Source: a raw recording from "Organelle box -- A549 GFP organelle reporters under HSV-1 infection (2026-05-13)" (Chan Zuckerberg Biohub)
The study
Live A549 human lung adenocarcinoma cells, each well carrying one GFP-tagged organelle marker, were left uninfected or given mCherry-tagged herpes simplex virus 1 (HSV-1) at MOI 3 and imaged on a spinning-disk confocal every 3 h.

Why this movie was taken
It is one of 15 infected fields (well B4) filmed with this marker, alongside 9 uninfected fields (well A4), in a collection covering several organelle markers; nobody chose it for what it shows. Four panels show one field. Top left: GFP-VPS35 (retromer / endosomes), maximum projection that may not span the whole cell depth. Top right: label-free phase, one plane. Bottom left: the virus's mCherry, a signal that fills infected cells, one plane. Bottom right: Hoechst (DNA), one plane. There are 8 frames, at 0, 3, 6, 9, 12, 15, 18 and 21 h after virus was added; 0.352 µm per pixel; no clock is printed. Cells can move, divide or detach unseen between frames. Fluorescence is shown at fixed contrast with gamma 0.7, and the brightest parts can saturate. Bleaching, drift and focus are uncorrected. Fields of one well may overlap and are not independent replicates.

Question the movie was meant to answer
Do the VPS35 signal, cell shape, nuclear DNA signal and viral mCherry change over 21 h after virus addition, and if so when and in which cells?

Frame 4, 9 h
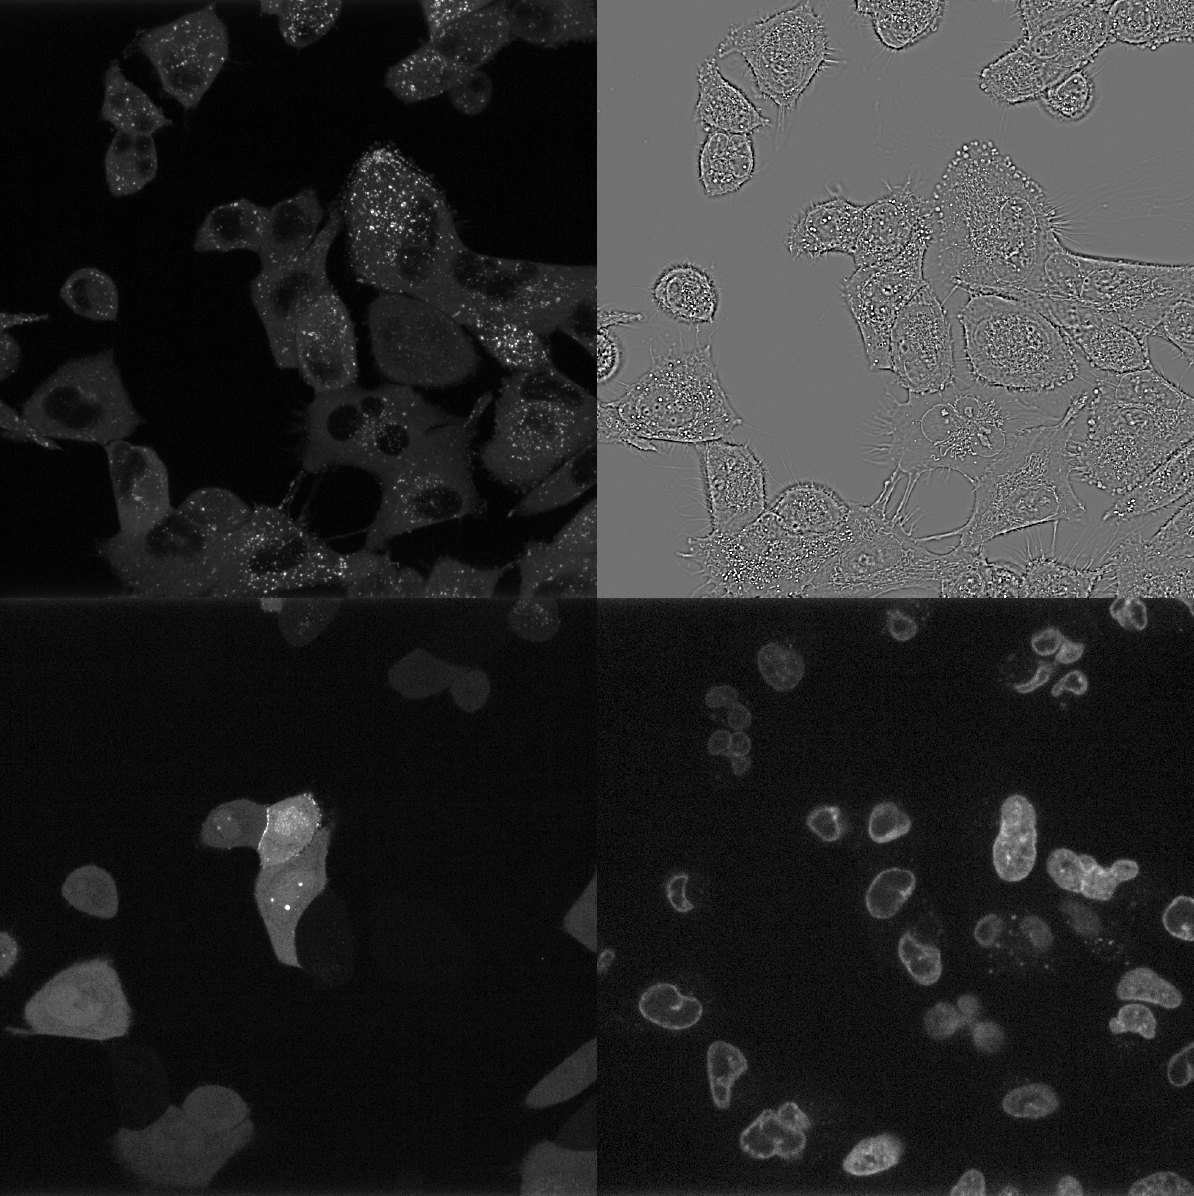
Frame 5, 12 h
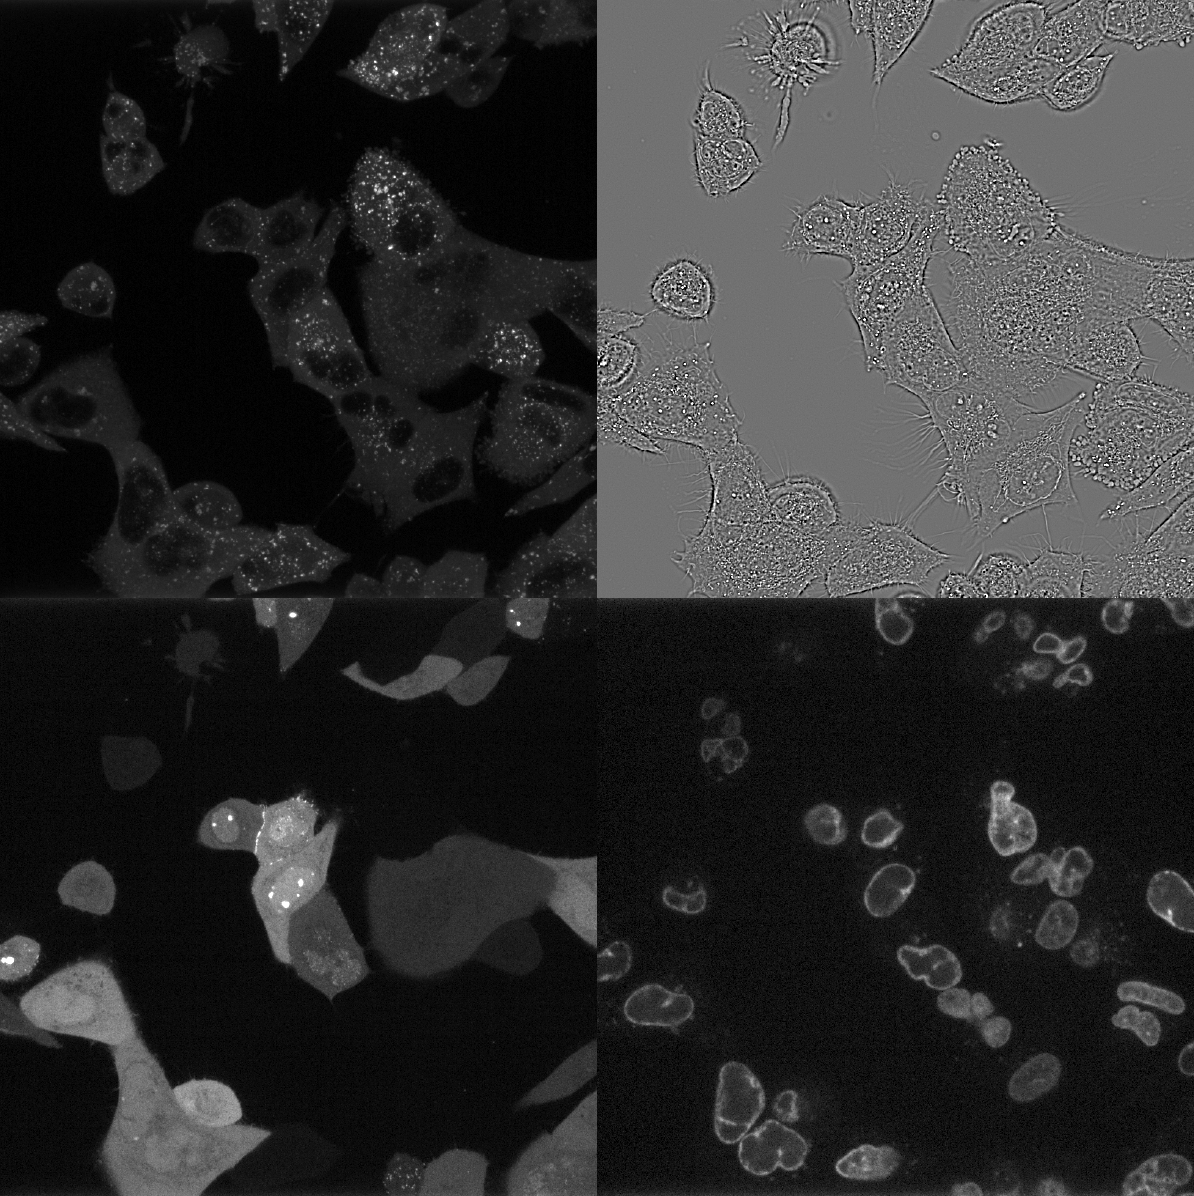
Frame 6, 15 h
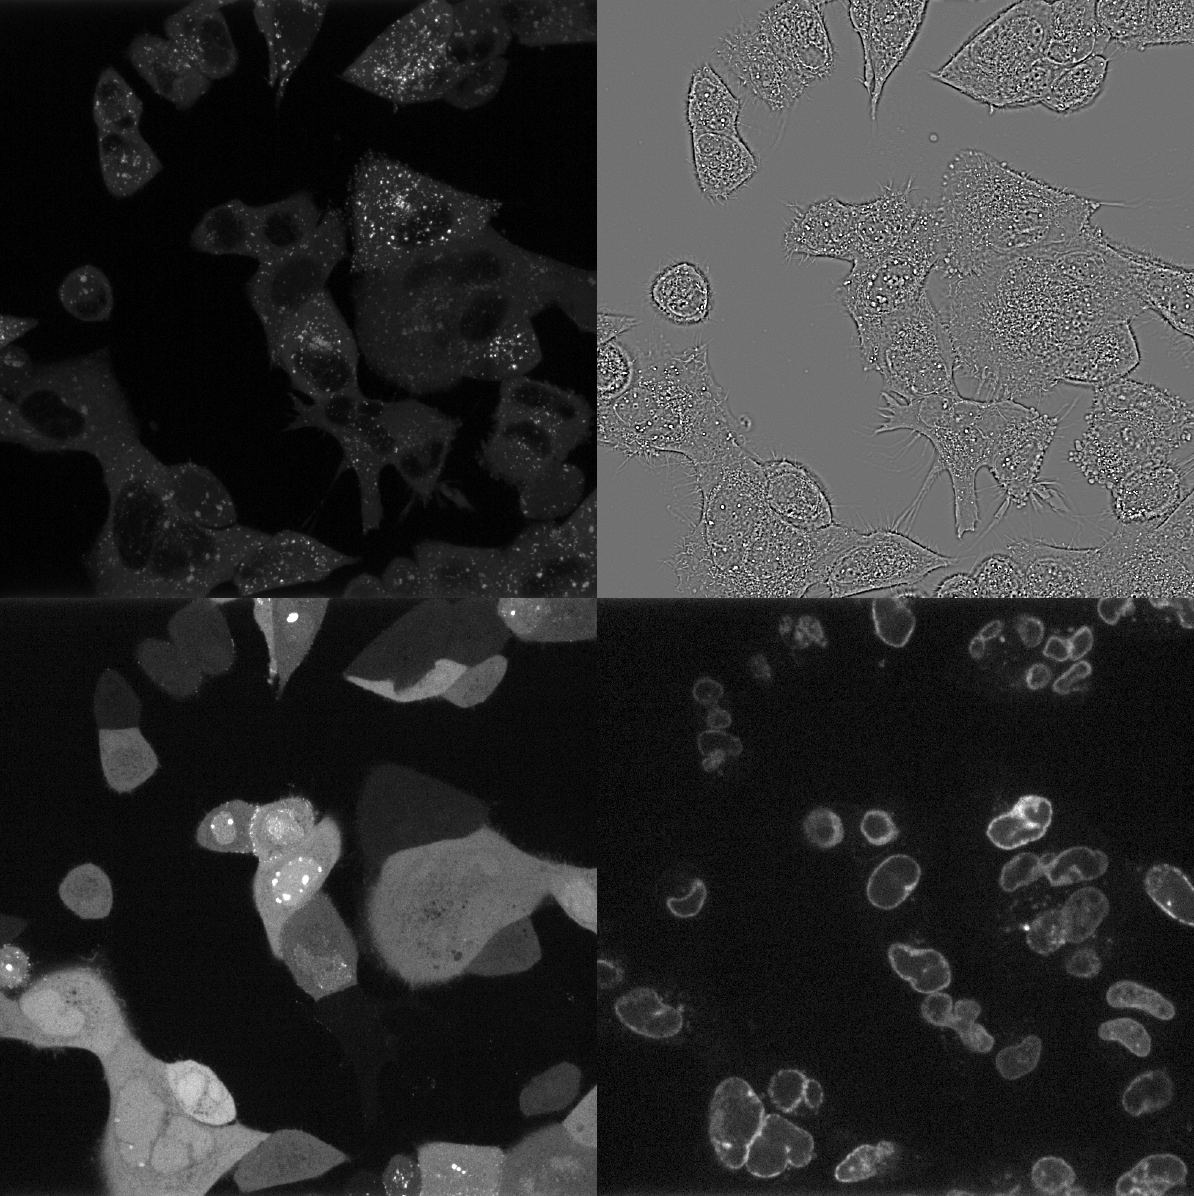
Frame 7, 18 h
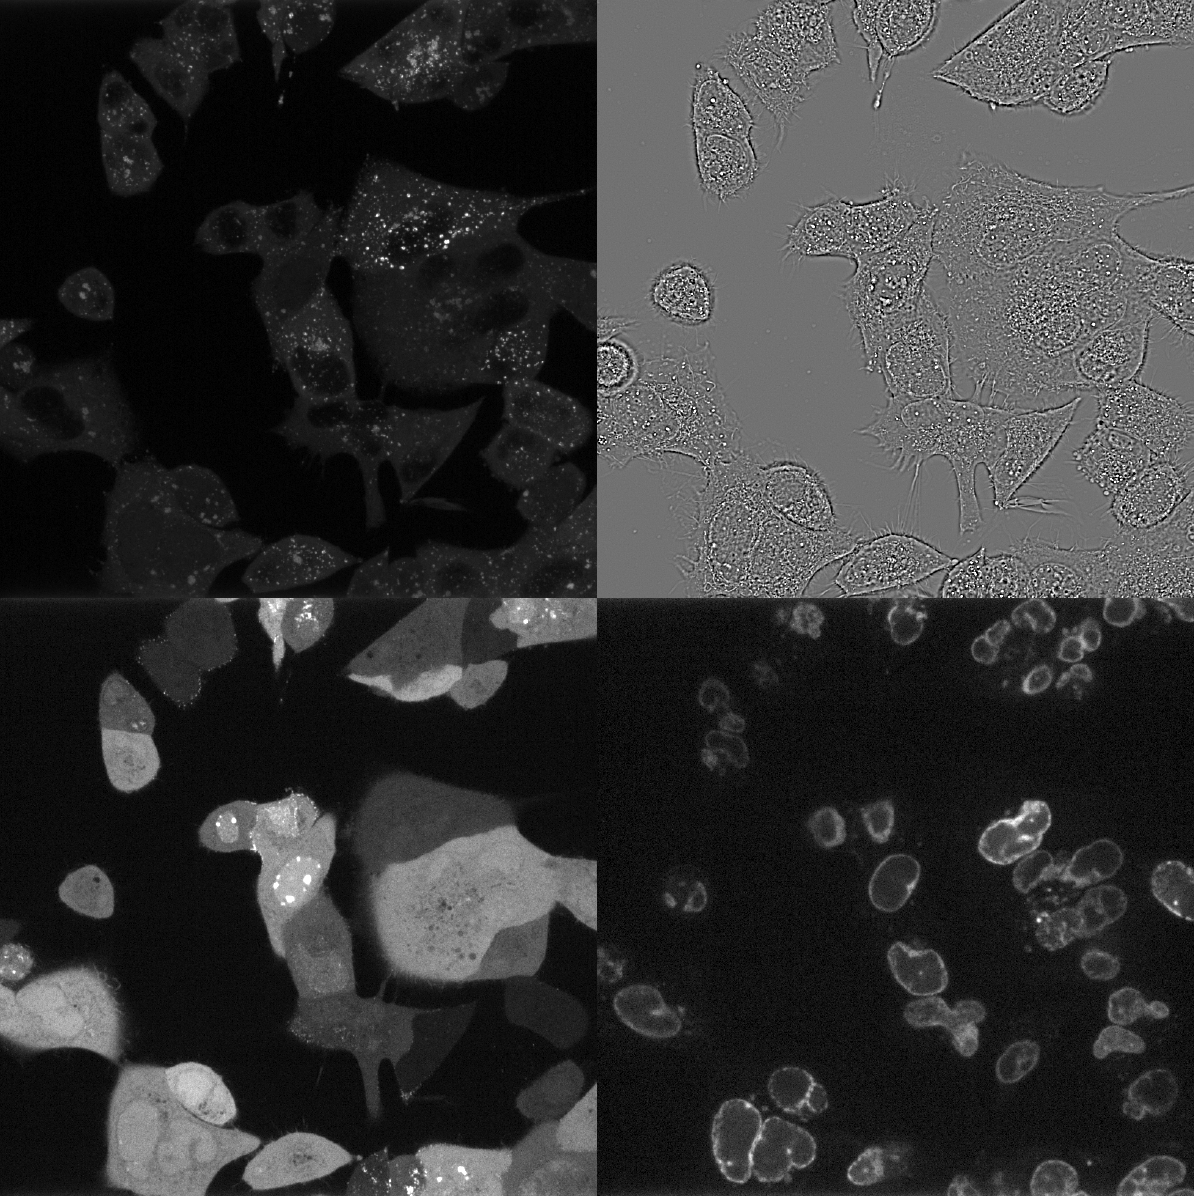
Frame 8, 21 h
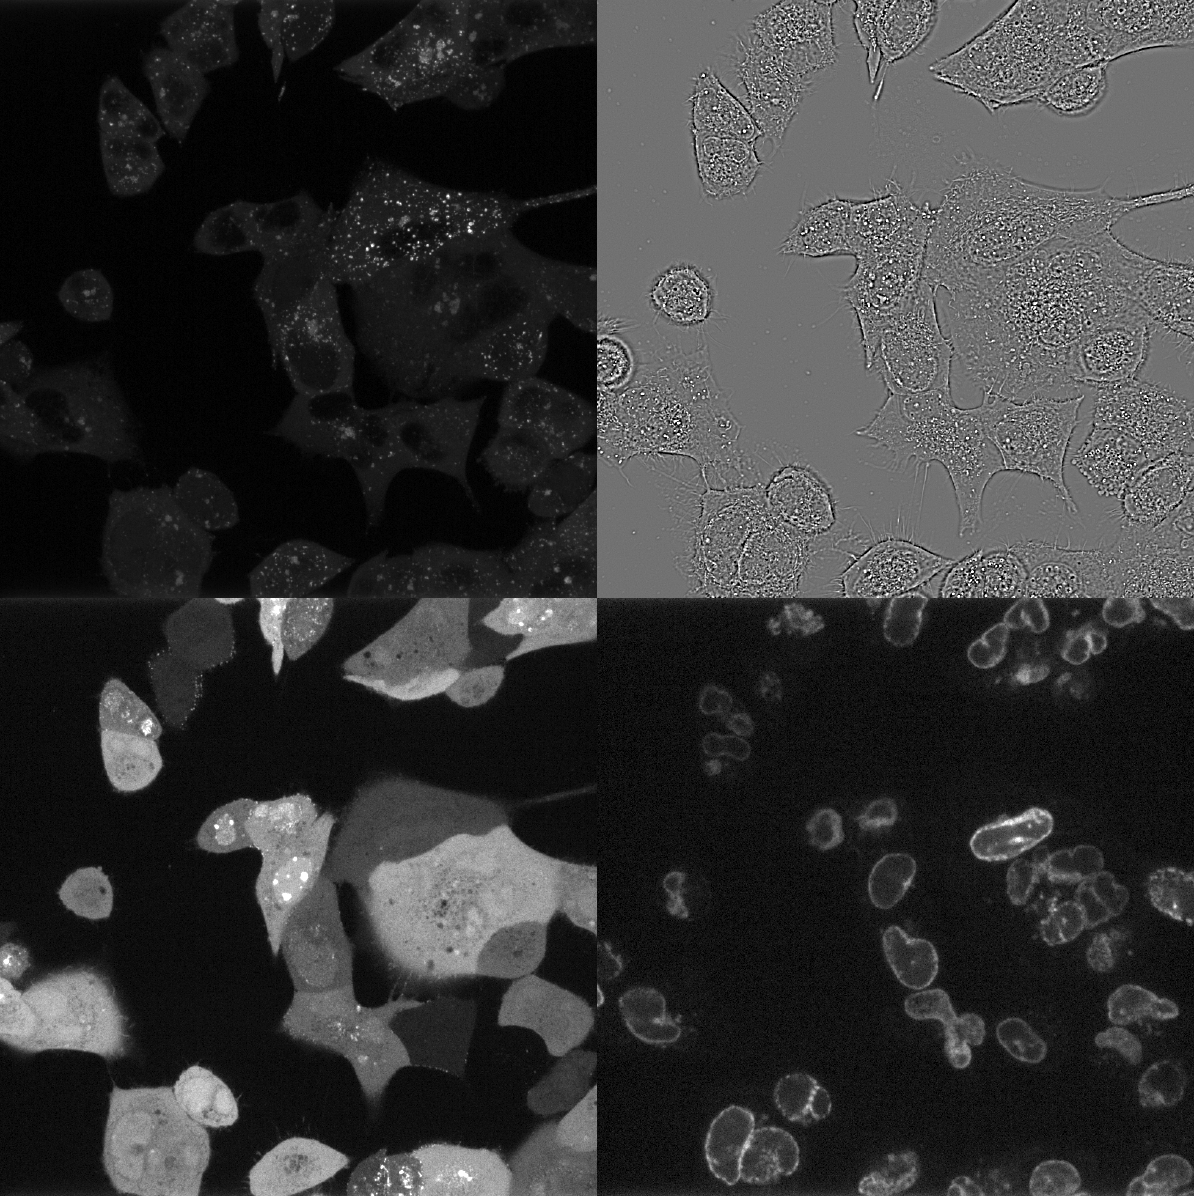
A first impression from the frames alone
Large nuclear mCherry foci form in some infected cells and not in equally or more strongly positive neighbours. Seen: the lower gap cell has a few small nuclear dots at 9 h that enlarge into big round bodies by 12-15 h with few additions. The upper cell of the upper-left pair gains foci at 18-21 h, while its brighter partner stays diffuse. The large merged cell and lower-left island become bright without such bodies. Foci therefore do not simply track expression level. Inference: growth of a fixed set of bodies suggests seeded accumulation, such as capsid assembly sites, condensates or protein aggregates, and cells may follow different late programmes. The tagged protein is not stated and the signal is one plane.

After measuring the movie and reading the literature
Some infected nuclei form viral dots, others don't
After herpes virus infection, 20 of 95 followed nuclei gathered the red viral signal into clear bright dots or grains, while 57 stayed smooth, many just as red, so the amount of red signal alone did not explain which nuclei formed dots.

What cannot be tested here comes first: the tagged viral protein is unnamed, and there is no 3D mCherry, capsid stain or genotype. Cause and mechanism are therefore inference.

What is seen is clear. In some infected cells the viral mCherry gathers into bright round bodies in the nucleus; in others it stays smooth. The lower gap cell is smooth at 6 h and has three nuclear bodies at 9 h and six or seven by 15-21 h, the largest nearly tripling in area; a stricter cut gives two rising to three or four. The upper cell of the upper-left pair gains bodies at 18-21 h beside a brighter, smooth partner. Growth is shown; a fixed, seeded set is not.

Across four infected fields I classified 95 tracked nuclei by eye: 20 had clear foci or grain, 18 weak or ambiguous dots, and 57 were smooth. Clear and smooth nuclei did not differ detectably in final mCherry level (AUC 0.52, 0.39-0.66) or onset (0.53, 0.39-0.69), and 17 of 20 clear nuclei had a smooth counterpart in the same field at least as bright and no later. The six brightest nuclei were all smooth. Against full independence, clear plus weak nuclei together were dimmer than smooth ones at 15 h (AUC 0.34, p=0.009) and 21 h (0.37, p=0.032); dots may simply show better on a dim background. The narrow claim is that level and onset do not suffice to explain the clear cases.

Green bleed-through does not explain the bodies, and two uninfected fields have none. The mCherry panel is one slice, not a projection, so it cannot create foci by overlap but can miss them, inflating the smooth count. Saturation and gamma truncate peaks and distort sizes. Three-hour gaps hide fusion and splitting. All fields share one well, and some nuclei share a cell.

Dots also appear in the cytoplasm and at cell edges of several punctate cells, which suits a capsid tag. Tagged VP26 is known to form such nuclear aggregates in a fraction of cells, often without capsids and apart from replication compartments (PMC3432071), and mCherry-VP26 HSV-1 exists (PMC11915863). I put a capsid-associated tag at about 60%.

That alone does not explain the smooth bright majority. A mixed stock, stalled assembly or missed planes remain open; tagged-VP26 stocks do throw mutants, though those reported are non-fluorescent (PMC5977239). Clonal purification of the virus, then VP5 staining in 3D, would separate these. The structures are a known kind; the level-and-onset comparison in live A549 cells is a modest addition.

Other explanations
These can coexist with the capsid-tag reading. 1) Mixed virus stock: some genomes make a particle-associated fusion, others free or assembly-incompetent mCherry. For: the 6 brightest nuclei are smooth; tagged-VP26 stocks are reported to be overgrown by mutants. Against: those mutants were non-fluorescent; no genotype here. About 0.3. 2) Same virus, but assembly stalled or tag unbound in some cells. For: Hoechst rim/core at 21 h does not differ (A 0.99, C 0.99; AUC 0.56, 0.40-0.73), so smooth nuclei do not look less advanced by that measure. Against: that measure is crude, rises in uninfected cells too (0.61 to 0.77), and a null result does not show equal stage. About 0.3. 3) Out-of-plane foci: the single mCherry slice can miss foci, inflating the smooth count; unlikely to be the whole cause in large flat smooth nuclei over several frames. About 0.1 as full cause. 4) Replication compartments: bodies are compact and do not fill the Hoechst-poor interior; ICP8 is absent from VP26 aggregates in print. About 0.07. 5) Level: not sufficient (A vs C AUC 0.52), but a modest inverse relation exists when weak dots are included (AUC 0.34-0.37). Partly this may be detectability, since dots show better on a dim background. 6) Saturation, bleed-through or display: under 0.05.

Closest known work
Nearest opened: PMC3432071. Same: tagged VP26 forms large nuclear aggregates in a fraction of cells, beside grainy nuclei; scored none/single/grainy/aggregate at 4-12 h (Fig. 4 caption), 25% aggregate-positive at 6 h and 70% by 10 h for one GFP strain; aggregates hold capsid proteins, often no capsids, and lack ICP8. Differs: fixed Vero and RPE cells, known tag, no following of single nuclei and no comparison with expression level in the parts read. Left as new: live following in A549 cells, and that level and onset do not separate the clear cases from smooth ones. PMC11915863 (opened in part): mCherry-VP26 HSV-1 shows nuclear capsid assembly sites and cytoplasmic capsids in skin; no smooth-versus-dotted comparison in passages read. PMC5977239 (opened in part): reviews VP26 aggregates and outgrowth of non-fluorescent mutants. PMC7948757 (opened in part): live VP26-eYFP/gM-mCherry HSV-1 and cell-to-cell stage differences; foci versus level not in passages read. PMC3116869 (abstract only): pseudorabies VP26-mRFP accumulates in nuclei while a separate dTomato reporter fills cells. PMC6570482, PMC12153267 (abstracts only): single-cell heterogeneity of HSV-1 infection and late protein.

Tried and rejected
Detector 1 (absolute threshold): foci rose from 2% to 80% with mCherry level, against the reading; rejected because texture and edges scale with brightness. Detector 2 (ratio): lower level predicted foci (AUC 0.62 for inverse, p=0.048); its positives included vacuoles and bright neighbours. Its nuclear/cytoplasmic ratio differed (1.15 vs 1.09, p=0.02) and was not pursued. Detector 3: cleaner, still 5 of 57 smooth nuclei flagged. Its two-peak look weakened and bimodality is not claimed. Higher R at onset in punctate nuclei (0.86 vs 0.14) is partly circular and not used; the gap and upper-left cells in fact start smooth. Visual classes were added as a check; A+B being dimmer counts against full independence from level.

